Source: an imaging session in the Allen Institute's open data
# An empty screen has its own cells: contrast changes who fires in upper visual cortex

A stronger image might be expected to make visual cortex more active. In the upper layers of this mouse's primary visual cortex it did not. While the animal ran, 3.5% of the recorded excitatory cells were active in front of a blank grey screen, and 3.5% were active in front of a bold moving grating. They were largely different cells. As contrast rose, activity passed from one group to the next.

The first group in this relay is the most striking. Twenty-eight cells fired when the mouse ran with nothing on the screen, and a grating of only 10% contrast more than halved their activity. Stronger gratings all but silenced the group, and slow, strong gratings kept it silent for about a second after disappearing.

## The circuit and the experiment

Layer 2/3 of primary visual cortex receives the visual signal mainly through layer 4, mixes it with feedback and signals about the animal's state, and sends the result to other cortical areas. Its excitatory pyramidal cells fire sparsely, under the control of several kinds of inhibitory interneuron. Somatostatin interneurons inhibit the pyramidal cells, and VIP interneurons inhibit the somatostatin cells.

The mouse was a 110-day-old female whose upper-layer excitatory cells (the Cux2 line) carried the calcium indicator GCaMP6f. A two-photon microscope followed eight planes, 75 to 250 µm deep, in a column 400 µm wide, 9.5 times a second for 63 minutes. Counting cells seen in two planes only once, there were 610 cell bodies. The 494 with repeated, clear calcium transients are the population described here. Activity is given as ΔF/F, the fractional rise in fluorescence above rest. A "burst" is an abrupt rise of at least 0.5, probably several spikes.

The mouse had no task. It ran on a disc for two thirds of the time while gratings drifted in eight directions, each shown for 2 s with 1 s of grey between. Two blocks varied contrast from 5% to 80% at a drift rate of 1 Hz. Two others varied the rate from 1 to 15 Hz at 80% contrast. Of the 1,120 trials, 26 were blank, and six minutes of unbroken grey divided the session in half.

The standard properties were all present. Of the active cells, 94% distinguished among the gratings. Among the 290 cells reliably tuned in the contrast blocks, 64% responded at least three times more to their best direction than to its opposite. Neighbours shared an orientation no more often than chance. Of the cells reliably tuned in the drift-rate blocks, 60% preferred 1 or 2 Hz.

## 1. Contrast hands activity from cell to cell

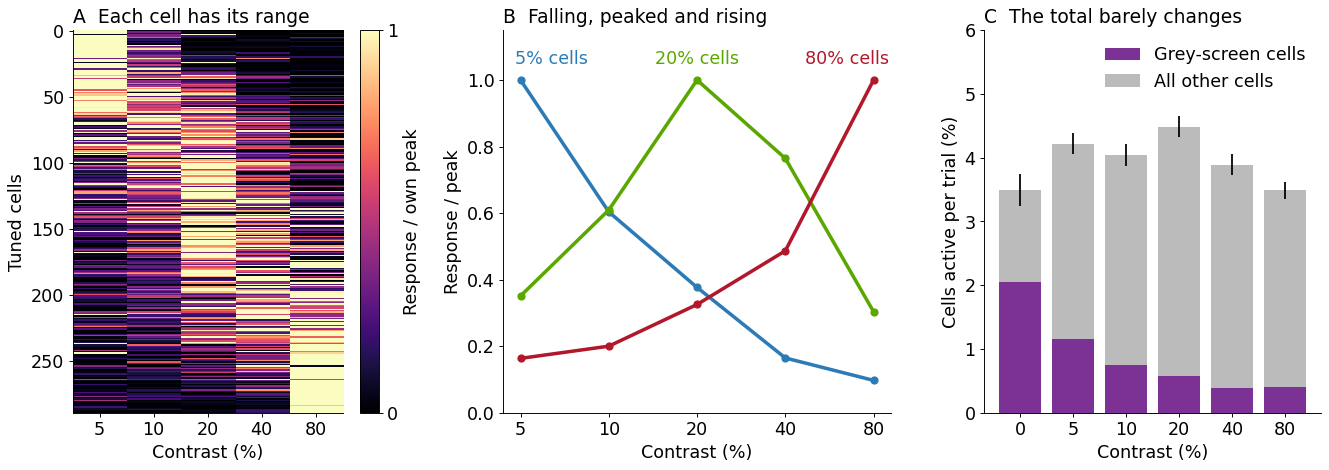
*A, B: responses at each cell's best direction, measured on trials not used to sort the cells. C: cells exceeding about 0.3 ΔF/F on a trial, during running.*

Only 83 of the 290 tuned cells (29%) responded best to the highest contrast. Another 123 (42%) preferred 20 or 40%, and 84 (29%) preferred 5 or 10%. The preferences were strong. Cells that preferred 5% gave just a tenth of that response at 80%. Cells that preferred 20% gave about a third of their peak at either end of the range. In all, 129 cells lost more than half their response at 80%, and 40 fell significantly, by more than half, on both sides of a middle peak.

Contrast preference was a stable trait. Between two blocks that began 34 minutes apart, 85% of the cells kept it to within one twofold step, where chance would give about half. Cells with different preferences were intermingled, with no clear gradient in depth.

The number of active cells hardly moved. During running, between 3.5 and 4.5% of cells were active on a trial at every contrast from zero to 80%. Mean activity even fell at high contrast: it was 0.05 on blank trials, 0.06 at 5% and only 0.03 at 80%. One measure did favour gratings: bursts came 1.6 to 1.9 times per cell per minute, against 1.0 on blank trials. But bursts, too, were no more frequent at 80% than at 5%.

The handover was incomplete, and that preserved the message. Of the 15 cells most active for a direction at 80%, about 4 were also among the top 15 at 5%, compared with 9 to 12 when the same grating was repeated. A readout that learned direction at 80% still named it on 77% of trials at 5%, where chance is 12.5%. The pattern of active cells also identified the contrast on 72% of trials, where chance is 20%.

Low-contrast preference is known in this mouse line. Millman and colleagues (2020, eLife) found that it is commonest in layer 2/3, that VIP cells respond at low contrast, and that somatostatin cells take over at high contrast. They found very few cells tuned to intermediate contrasts, so the 14% here stands out, although the criteria differ. A probable mechanism is that excitation reaches each cell's threshold at its own contrast, and is then overtaken by inhibition that keeps growing. A peaked curve would mark the range between the two crossings.

## 2. A few cells carry the response to running on an empty screen

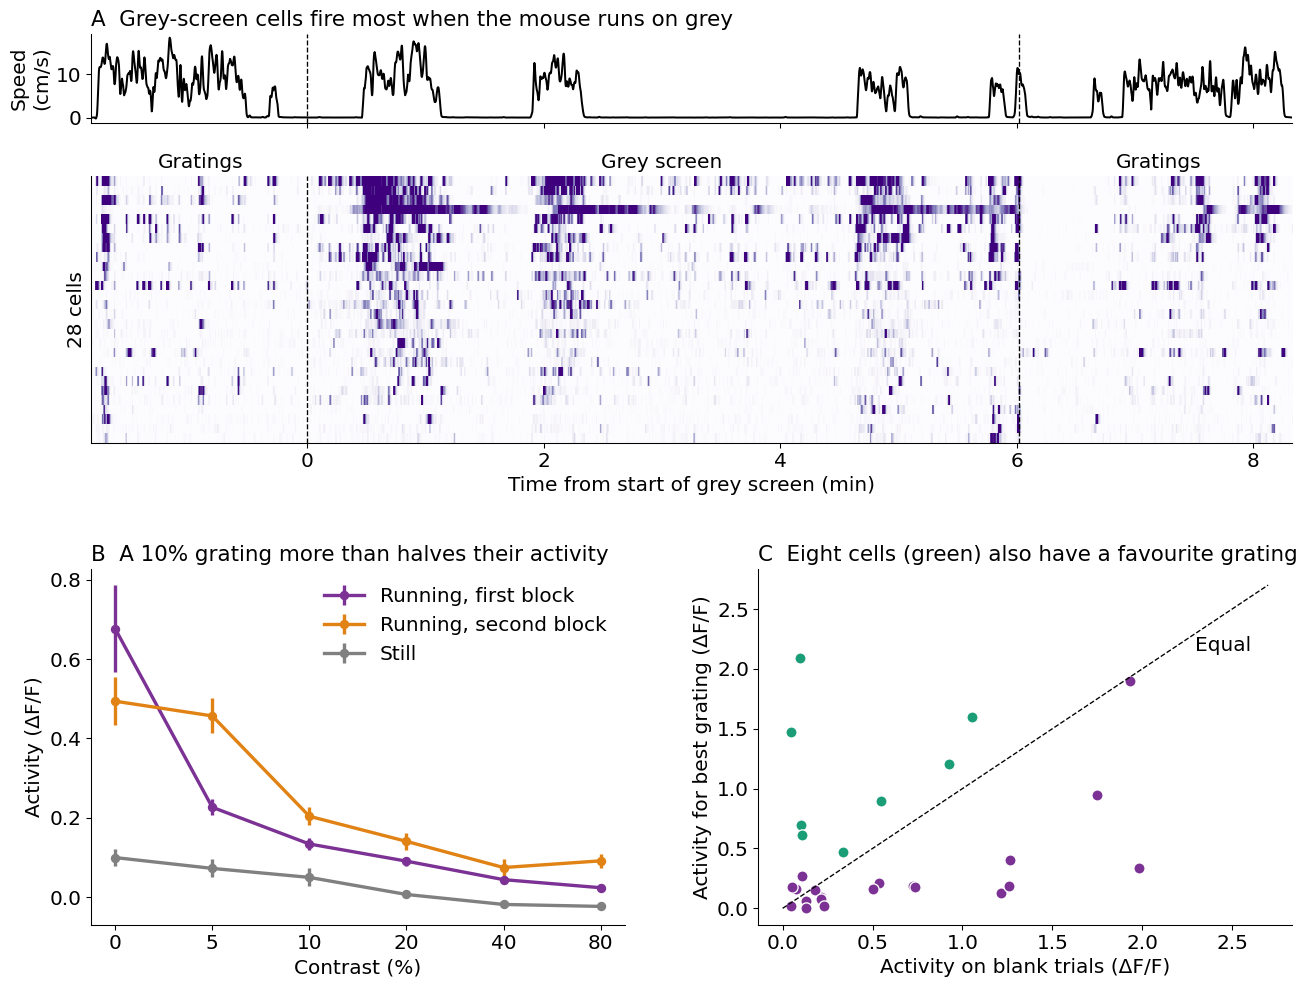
*A: the 28 grey-screen cells around the long grey period; darker means more active. B: their mean activity on blank and grating trials, with the two contrast blocks shown separately for running. C: each cell during running, with its best grating chosen on separate trials; green cells exceeded both their blank level and 0.3 ΔF/F.*

When the mouse ran during the long grey period, bursts became about 70% more frequent, but the rise was not shared across the layer. Just 28 cells, 6% of the population, rose by more than 0.2 ΔF/F. Shifting the running record in time typically produced two such cells, and never more than 11. These grey-screen cells, probably the end of a continuum, averaged 0.88 during running and 0.13 at rest, and they produced two thirds of all bursts during those runs. The remaining 466 cells showed no net gain: they burst 0.49 times a minute during running and 0.59 times at rest.

Largely the same cells returned from one run to the next. Cells picked in one half of the grey period carried 67 to 89% of the population's running increase in the other half. They were scattered across the field and through all eight planes.

Running was not enough to drive them. On the blank trials hidden among the gratings, they reached 0.65 in the running mouse. A 5% grating cut this to 0.31, a 10% grating to 0.17 and an 80% grating to 0.06. The effect of 5% was strong in the first contrast block but not evident in the second, which had only four running blanks; 10% more than halved their activity in both. Twenty-five of the 28 lost more than half their activity at 80%, and all eight directions suppressed the group. Because the mouse ran at similar speeds across these trials, movement of the brain is unlikely to explain the difference. The suppression was also plain in the raw fluorescence, before any correction for surrounding tissue.

Grey was not the best stimulus for all of them. Eight cells had one grating that drove them more than a blank screen did. For five it was a faint one, of 5 or 10% contrast, but two responded to a single direction at 80%.

Cells that patterns switch off are known as suppressed-by-contrast cells, and other work offers two explanations for those seen here. Cells that fire when an animal runs without the expected visual flow have been read as signalling a prediction error, computed as motor excitation minus visual inhibition. Muzzu and Saleem (2021, Cell Reports) argued that ordinary visual tuning, amplified by running, can produce such signals. Here, motion that running could never cause suppressed the cells too, so any prediction they test must be crude.

Alternatively, grey may itself be their stimulus. The visual thalamus sends cortex a rhythm near 60 Hz that is prominent on a grey screen, grows with running, is suppressed by contrast and vanishes in darkness (Saleem and colleagues, 2017, Neuron). The grey-screen cells match the first three properties. That they follow this input is a guess, but it predicts that they would stop firing in the dark.

## 3. Slow, strong gratings leave a silence behind

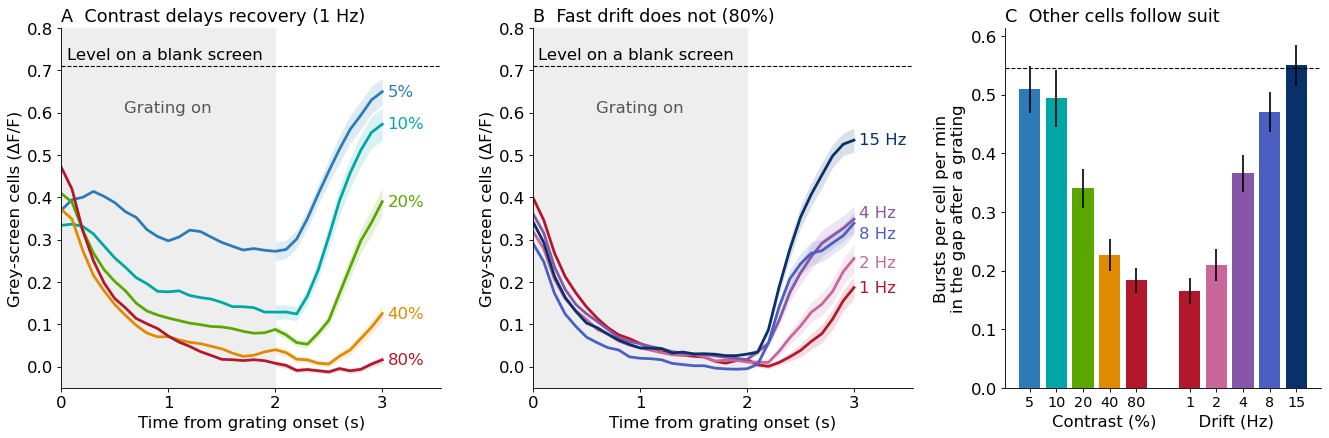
*All panels show running trials. A, B: grey-screen cells during and after a grating. C: bursts in the other 466 cells just after a grating. Dashed lines mark blank-trial levels.*

The grey-screen cells did not simply resume when grey returned. The group's first burst came a median of 0.3 s after a 5% grating, 0.65 s after 20% and 1.0 s after 40%. After 80%, the whole group stayed without a burst until the next trial on nine occasions in ten. Near the end of the one-second gap, they had regained 86% of their blank-screen level after the faintest grating and none of it after the strongest. On seven occasions when a blank trial followed a slow, strong grating, full recovery took about 2 s.

The rest of the layer shared the silence. Its burst rate in the gap fell from 0.51 per cell per minute after a 5% grating to 0.18 after 80%. Cells that had not burst during the grating were affected too.

The silence reached into the next stimulus. Mean activity during a 5% grating was 0.07 if the previous grating had also been 5%, and 0.03 if it had been 80%. This was more than calcium lingering from the gap, since new bursts also fell, by about 40%. One trial later the effect was undetectable. The one-second grey gap is therefore no neutral baseline for these cells: it carries a graded record of what was just seen.

The mouse did slow a little after strong gratings, but the silence was just as deep on trials without slowing. The probable cause is contrast adaptation, a temporary loss of drive after strong stimulation. The next result narrows down what kind.

## 4. Suppression during a grating and silence after it come apart

At 80% contrast, every drift rate from 1 to 15 Hz pushed the grey-screen cells down to 5% or less of their blank-screen level. What followed depended on the rate. By the end of the gap they had recovered to 19% after 1 Hz, 45% after 4 Hz and 71% after 15 Hz. Twenty-five of the 28 cells recovered further after the fastest grating than after the slowest, and the difference appeared in both blocks. After 15 Hz, the other cells burst at their full blank-screen rate.

A 15 Hz grating thus shuts the group off almost completely while leaving little trace. A slow 20% grating suppressed it less, yet allowed only about half recovery. The 15 Hz grating also drove the surrounding pyramidal cells least of all, so their summed activity is unlikely to be what recruits the suppression. Nor does their fatigue explain the silence afterwards. Faint gratings drove them about as much as strong ones and left almost none. Among repeats of one grating, larger population responses were followed by slightly better recovery (rank correlation 0.22), perhaps because arousal raises both.

These results suggest two processes. One is fast, sensitive to faint and rapid patterns, and ends with the stimulus; feedforward inhibition or a withdrawal of thalamic drive would fit. The other builds up under slow, strong patterns and decays over one to two seconds; adaptation earlier in the pathway or slow inhibition would fit. Both assignments are guesses.

The depth of the silence also varied over the session. The same 80%, 1 Hz grating allowed 19% recovery in the drift-rate blocks but none in the contrast blocks. Much of that difference came from the first block, when the mouse ran without pause, so it may reflect the animal's state as much as the surrounding gratings.

## 5. Running doubles responses to faint and strong patterns

Running nearly doubled the tuned cells' responses to their best grating, a factor of 1.9 when running and still trials came from the same block. The gain appeared at both ends of the relay. With preferences judged from both states, it was 2.3 (95% interval 1.7 to 2.9) for cells that preferred 5% contrast, 1.5 (1.3 to 1.9) for those that preferred 20%, and 2.1 (1.8 to 2.5) for those that preferred 80%. Cells picked for preferring 5% during running alone gained threefold or more, but that choice favours cells that depend on running. These figures exclude the grey-screen cells. Running did not create the preference for faint patterns, since the 5% cells still responded little to 80% at rest.

Even at half strength, the layer conveyed direction well. At 5% contrast, a readout that learned from both states identified direction on all 26 running trials and on 20 of 23 still trials. At 80% it made no errors in either state.

Millman and colleagues proposed that running recruits VIP cells, which release pyramidal cells from inhibition when input is weak. That could explain the gain at 5%. Strong gratings suppressed their VIP cells, however, so the similar gain at 80% probably has another source. Interneurons were not targeted here and no pupil measurements were available, so running stands for the whole aroused state that accompanies it.

## 6. Spontaneous activity favours the low-contrast cells

A cell's contrast preference predicted what it did with no stimulus. During the six grey minutes, 61% of the cells that preferred 80% contrast never burst, compared with 11% of those that preferred 5%. The groups in between fell in order. Even without the grey-screen cells, the 5% group burst five times as often as the 80% group. This was not a matter of visibility, because the two groups burst about equally often over the rest of the session.

Direction preference left a much weaker mark. Across repeats of a grating, cells with the same preferred direction fluctuated together with a correlation of 0.038, against 0.015 for cells with perpendicular preferences. On grey, in the resting mouse, the values were 0.032 and 0.026. That small excess beat shuffled preferences, but it was undetectable during running. The grey-screen cells were somewhat more closely linked, at about 0.06 even at rest.

Spontaneous activity here thus looks mainly like the zero-contrast end of the relay, with only a faint echo of the groups that gratings recruit. Stronger connections between similarly tuned cells, known from other work, could supply that echo. The high-contrast cells probably sit too far below threshold to join in.

## 7. An outsized cell, and ten cells of the first minute

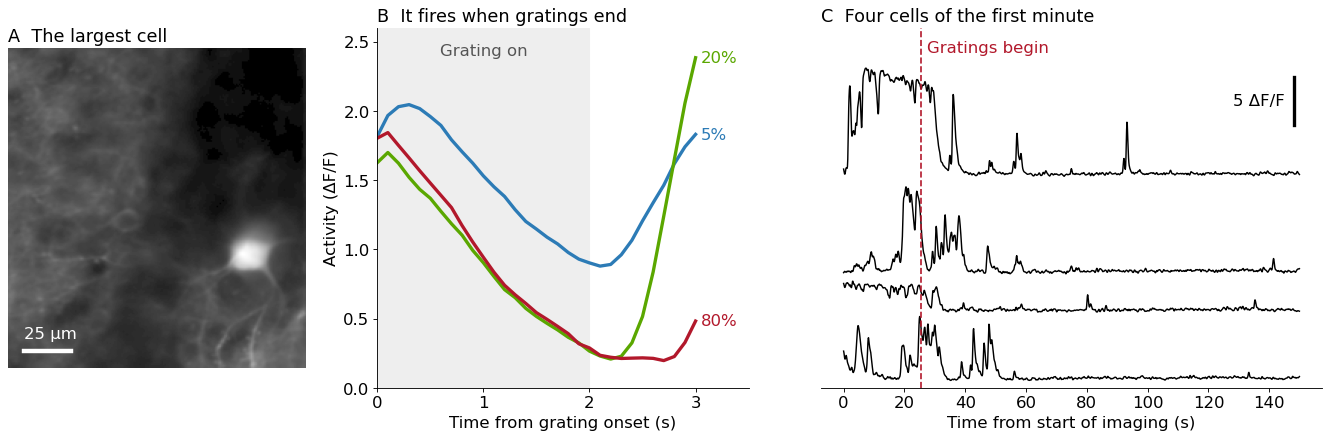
*A, B: the largest cell and its mean activity around gratings during running. C: four of the cells that were intensely active as imaging began.*

The largest cell lay in the shallowest plane, 75 µm down. It measured about 21 µm across, against a typical 14 µm, and was very bright, with thick processes spreading within the plane. Its slow signal set it apart from the 494, but it behaved like a grey-screen cell. Running excited it, gratings suppressed it, and it fired when they ended, earlier after 20% contrast than after 80%. Its shape and position suggest that it may be a stray labelled interneuron. A pyramidal cell overloaded with indicator is also possible.

Ten other cells were intensely active as imaging began, at more than twice any level they sustained after the opening two minutes. No later stretch of equal length had more than two such cells. One held a ΔF/F near 10 for about 25 s, whereas its best later 20-second average was 1.1. It went on producing ordinary transients, so it had not died. The mouse was running in front of grey for the 20 s before the first grating, but most of these cells ignored the same situation half an hour later. Conversely, only 7 of the 28 grey-screen cells were active in that opening run, against 16 to 22 in the main runs of the long grey period. The early cells may report the arousal or novelty of the session's start, or a passing effect of the laser. A single occurrence cannot separate these.

## What this adds up to

In this one column of one running mouse, layer 2/3 kept a small, nearly constant fraction of its cells active across contrasts, and expressed contrast through which cells those were. The sequence began at zero contrast, with cells that running excited and most gratings suppressed. Whether those cells form a lasting type, and which inputs switch them off, this session cannot say. It does show that a grey screen is a distinct, active condition for this circuit, and that the circuit takes about two seconds to return to it after a slow, strong pattern.

